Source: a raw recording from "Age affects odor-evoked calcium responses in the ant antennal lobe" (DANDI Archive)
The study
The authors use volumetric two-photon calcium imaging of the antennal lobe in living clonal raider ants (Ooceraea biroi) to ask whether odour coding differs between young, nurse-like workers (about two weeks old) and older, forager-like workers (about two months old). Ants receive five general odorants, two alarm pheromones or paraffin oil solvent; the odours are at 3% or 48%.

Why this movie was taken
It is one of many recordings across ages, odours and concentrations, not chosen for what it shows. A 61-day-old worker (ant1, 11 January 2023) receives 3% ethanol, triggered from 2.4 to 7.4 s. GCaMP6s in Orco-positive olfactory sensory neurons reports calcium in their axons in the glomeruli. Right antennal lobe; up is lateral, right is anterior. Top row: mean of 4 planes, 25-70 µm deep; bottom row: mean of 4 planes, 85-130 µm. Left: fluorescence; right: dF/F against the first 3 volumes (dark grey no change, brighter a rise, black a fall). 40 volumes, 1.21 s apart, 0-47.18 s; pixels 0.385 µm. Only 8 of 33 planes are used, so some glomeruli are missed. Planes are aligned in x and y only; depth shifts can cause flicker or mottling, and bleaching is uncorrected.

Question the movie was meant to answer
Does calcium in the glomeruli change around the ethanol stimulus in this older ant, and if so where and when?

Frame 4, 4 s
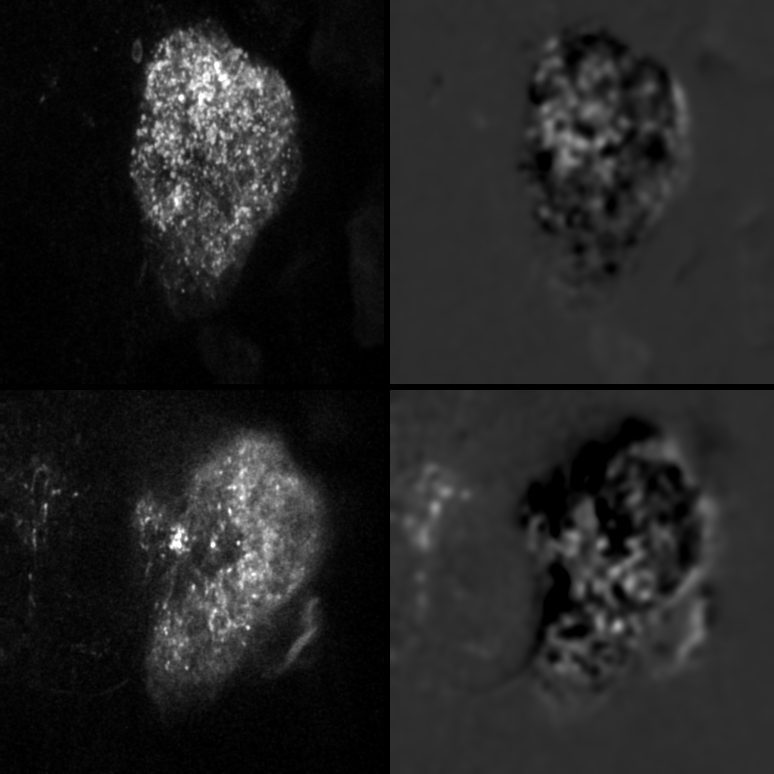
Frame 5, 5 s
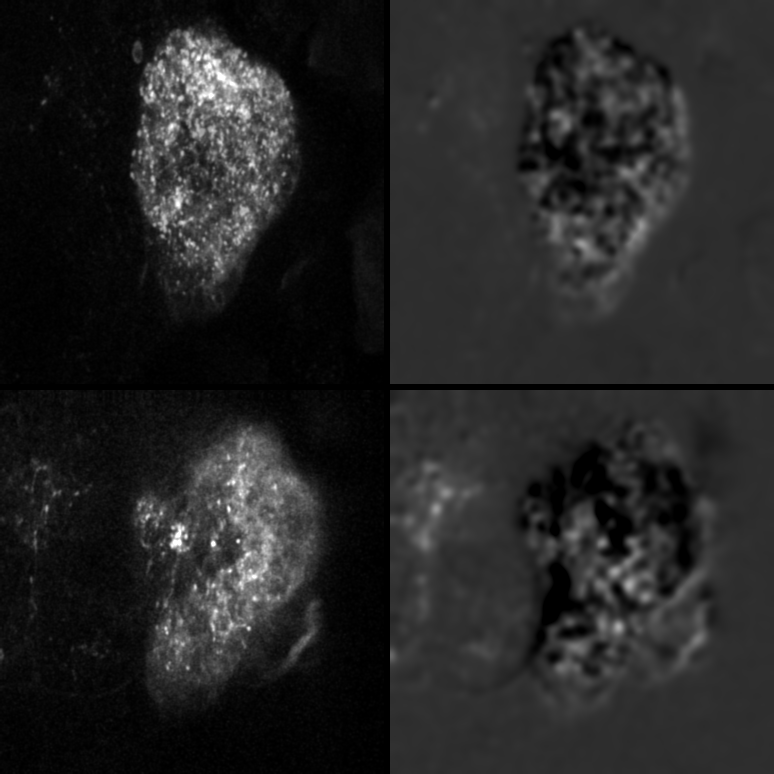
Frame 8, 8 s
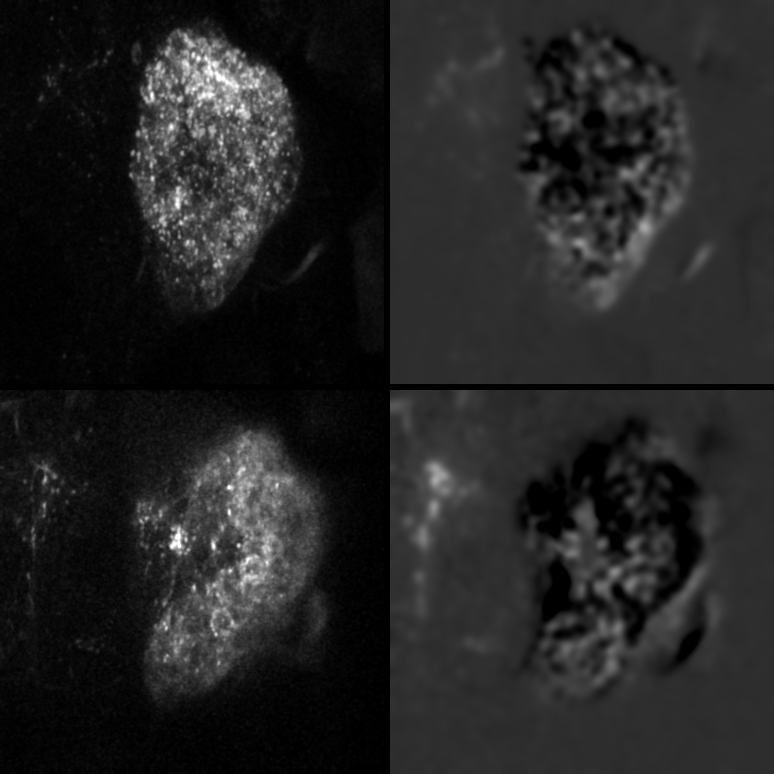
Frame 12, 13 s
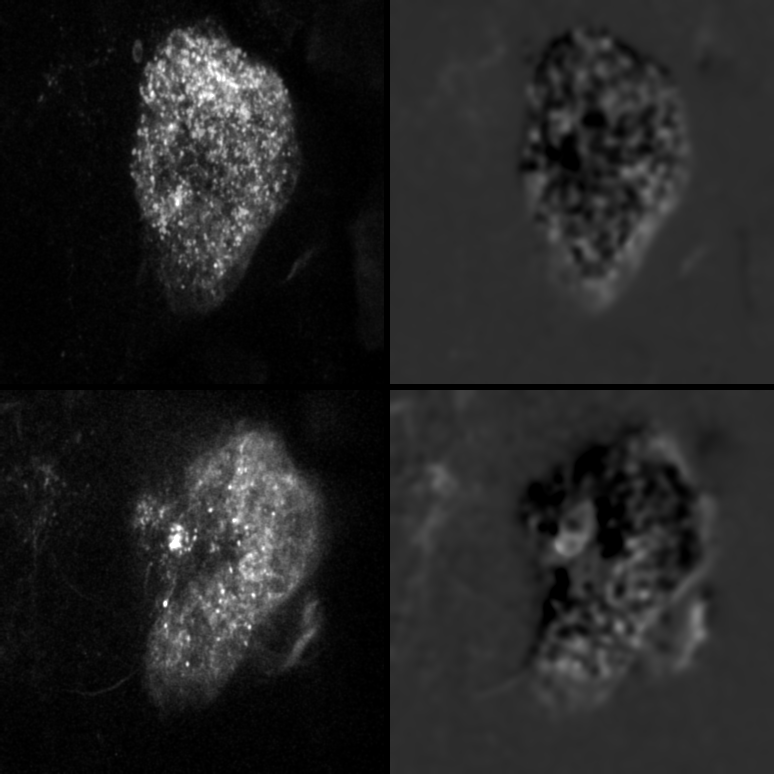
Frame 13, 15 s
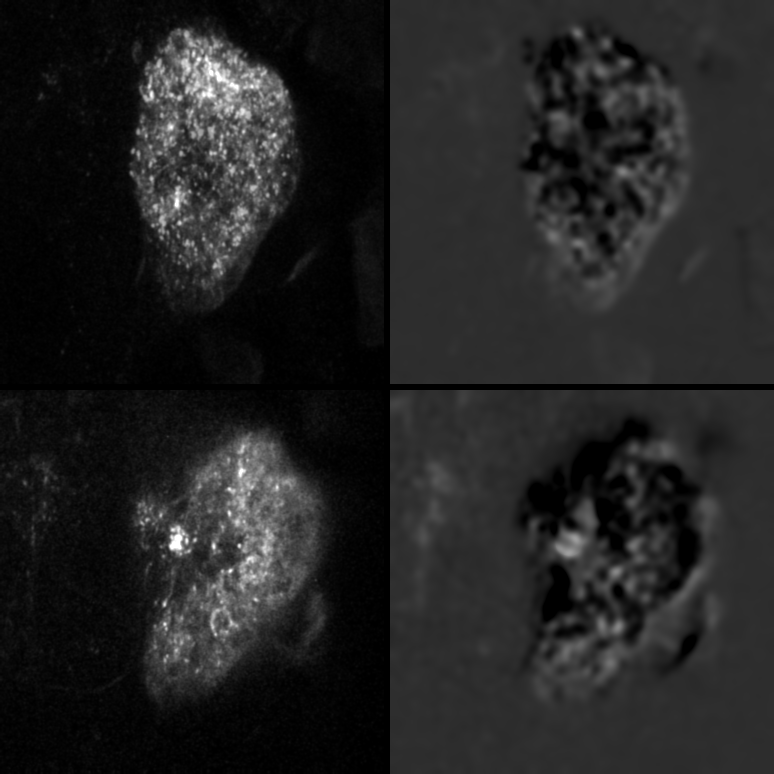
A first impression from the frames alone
A labelled arbor outside the glomeruli brightens within about a second of the ethanol trigger and decays over more than 10 s. Seen: the arbor is faint at rest, clearly brighter at 4 s, near its peak at 7-8 s, fading from 12 s and almost gone from the dF/F map by about 18-21 s. Its course is smooth while the anteromedial structure and lobe terminals jump between volumes. My notes record a similar onset in a second ethanol trial with a nearly still lobe. Inference: calcium in a GCaMP6s-expressing neurite rather than tissue entering the planes. A labelled arbor outside the glomeruli is not explained by the background. It could be a stray sensory axon, a mouthpart afferent, or an Orco-negative neuron tracking arousal, airflow or movement.

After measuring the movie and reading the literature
Neurites outside the ant's smell centre light up
In one older ant, beaded nerve branches behind the brain's first smell centre brightened soon after each of two ethanol puffs and, more weakly and later, with another odour, but with no odour-free recording available it is not shown that smell caused it.

The decisive controls are missing: no odour-free trial, no behaviour, no full stack and no co-stain were available. What follows concerns one ant.

This line is described as expressing GCaMP6s specifically in olfactory sensory neurons, so activity is expected inside the antennal lobe. Yet a thin, beaded, branching arbor behind the lobe is labelled too, and it brightens around the ethanol stimulus. In the deep planes it is flat for three volumes, 1.7 above baseline by the fourth (from 3.6 s), peaks near threefold above baseline at 8.5 s, and is back by about 25 s. Shallow branches start one volume later. The reader's 'within about a second' cannot be resolved at this volume rate.

The same ant's other movies agree in 2 of 2. In the second ethanol trial the onset volumes are identical, and 18 of the 26 beads defined in the first movie rise. With ethylpyrazine only 4 of 26 rise in the same window, and the shallow branches and a small patch rise three to four volumes later. Among three other ants, one shows a comparable arbor, rising later; two do not clearly.

Movement is the main worry. The main movie jumps in depth at onset, and a smaller shift precedes the ethylpyrazine rise. But when the lobe is in a matched position, the arbor is bright after the trigger and dim before it or much later, in all three movies. Averaging four planes could let a neurite slip in or out, so sizes are uncertain; I still conclude that it is calcium.

The cause is open. Equal ethanol onsets and a later ethylpyrazine onset favour odour, or a reaction to odour, over a valve click. Against that, the deep arbor was already bright before the trigger in the second ethanol trial, and with ethylpyrazine it peaked about 12 s after the stimulus ended. The deep arbor also rises a volume before the lobe responds to 48% isopropanol in another ant, which fits airflow or state as well. Movement-linked aminergic activity is known in flies.

The cells are also unknown. The nearest opened work is Orco-driven label of mouthpart axons in mosquitoes; reporter leak occurs in flies. Shape suggests central neurons, by inference only. The source paper measures only the lobe; the earlier paper on the line could not be opened. Measuring the arbor in this ant's paraffin oil and 21 odour trials, with a co-stain, would settle it.

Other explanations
1. Depth motion bringing neurites into the sampled planes. For: the jump at onset in the main movie; a smaller lobe shift just before the ethylpyrazine rise; planes 15 um apart; a curved process that looks different before and after. Against: matched-position comparisons in all three same-ant movies, smooth decay, fixed beads. Main cause about 8%; it probably inflates the first step.

2. Arousal, movement or startle signal in labelled central neurons. For: brain jump, pre-trigger activity in the second ethanol trial, late frame-17 rise with ethylpyrazine, walk-linked aminergic activity in flies (PMC10168698). Against: equal onset in two ethanol trials. About 40%; behaviour unmeasured.

3. Airflow or valve response. For: early onset; deep arbor rises at frame 4, while the lobe of another ant given 48% isopropanol is -0.02 at frame 4 and 0.10-0.12 at frame 5 (different ant, odour and dose). Against: the ethylpyrazine rise is 3-4 volumes later although the valve sequence should be the same (one trial). About 12%.

4. Orco-positive afferents ending outside the lobe. For: mosquito mouthpart axons reach the suboesophageal zone (PMC5063964). Against: position behind the lobe at 25-130 um, but the region is not identified. A cell-identity rival, about 40%, compatible with 2 and 3.

5. Scatter or whole-field brightening: under 2%; background nearly flat and signal confined to beads.

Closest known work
Nearest opened: PMC5063964 (passages): Orco-QF2 in Anopheles labels proboscis neurons ending in the suboesophageal zone. Same: Orco-driven label outside the antennal lobe. Differs: mosquito, anatomy only, glomerular form. Left as new: an activity change at stimulus time in a beaded arbor behind the lobe of one ant.
PMC11265976 (source, opened): same recordings; measures only the lobe.
PMC9020824 (opened, passages): fly Ir25a and Ir76b lines label the SEZ, and a UAS-GFP control leaks weakly there; so such label may be sensory or leak.
PMC10168698 (opened, passages): fly dopaminergic and octopaminergic neurons rise with walking; state signal, not odour, not ants.
PMC9917304 (opened, passages): pan-neuronal GCaMP honey bee with lateral horn and mushroom body odour responses; not an Orco line.
PMC12321263 (abstract only): odours activate fly gustatory neurons.
PMC13733831 (opened, short text only): ant developmental activity; no match.

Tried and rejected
Depth motion as sole cause: judged unlikely by matched lobe position, not excluded as a contributor. Background brightening: rejected. Chance bead choice: main-movie test circular; cross-movie margin narrow, and one deep null mask exceeded the observed rise. Fixed valve click: weakened by one ethylpyrazine trial. 'No glomerular response to ethanol': dropped, because post-selected lobe spots rise 0.15-0.24 at frames 4-7 in the second ethanol trial, and 0.33-0.38 at frame 7 with ethylpyrazine, about when the arbor rises. Traces in other3, other2 and other5 use post-selected pixels. A deep lobe spot rising slowly with ethylpyrazine was not pursued. Literature searches found no Orco-driver label outside the lobe in ants.

Projection and averaging: each panel averages 4 planes 15 um apart, aligned in x and y only. This cannot create beads, but it lets a neurite enter or leave a sampled plane, and it blurs timing within the 1.2 s volume. The dF/F display was not used for measurement.

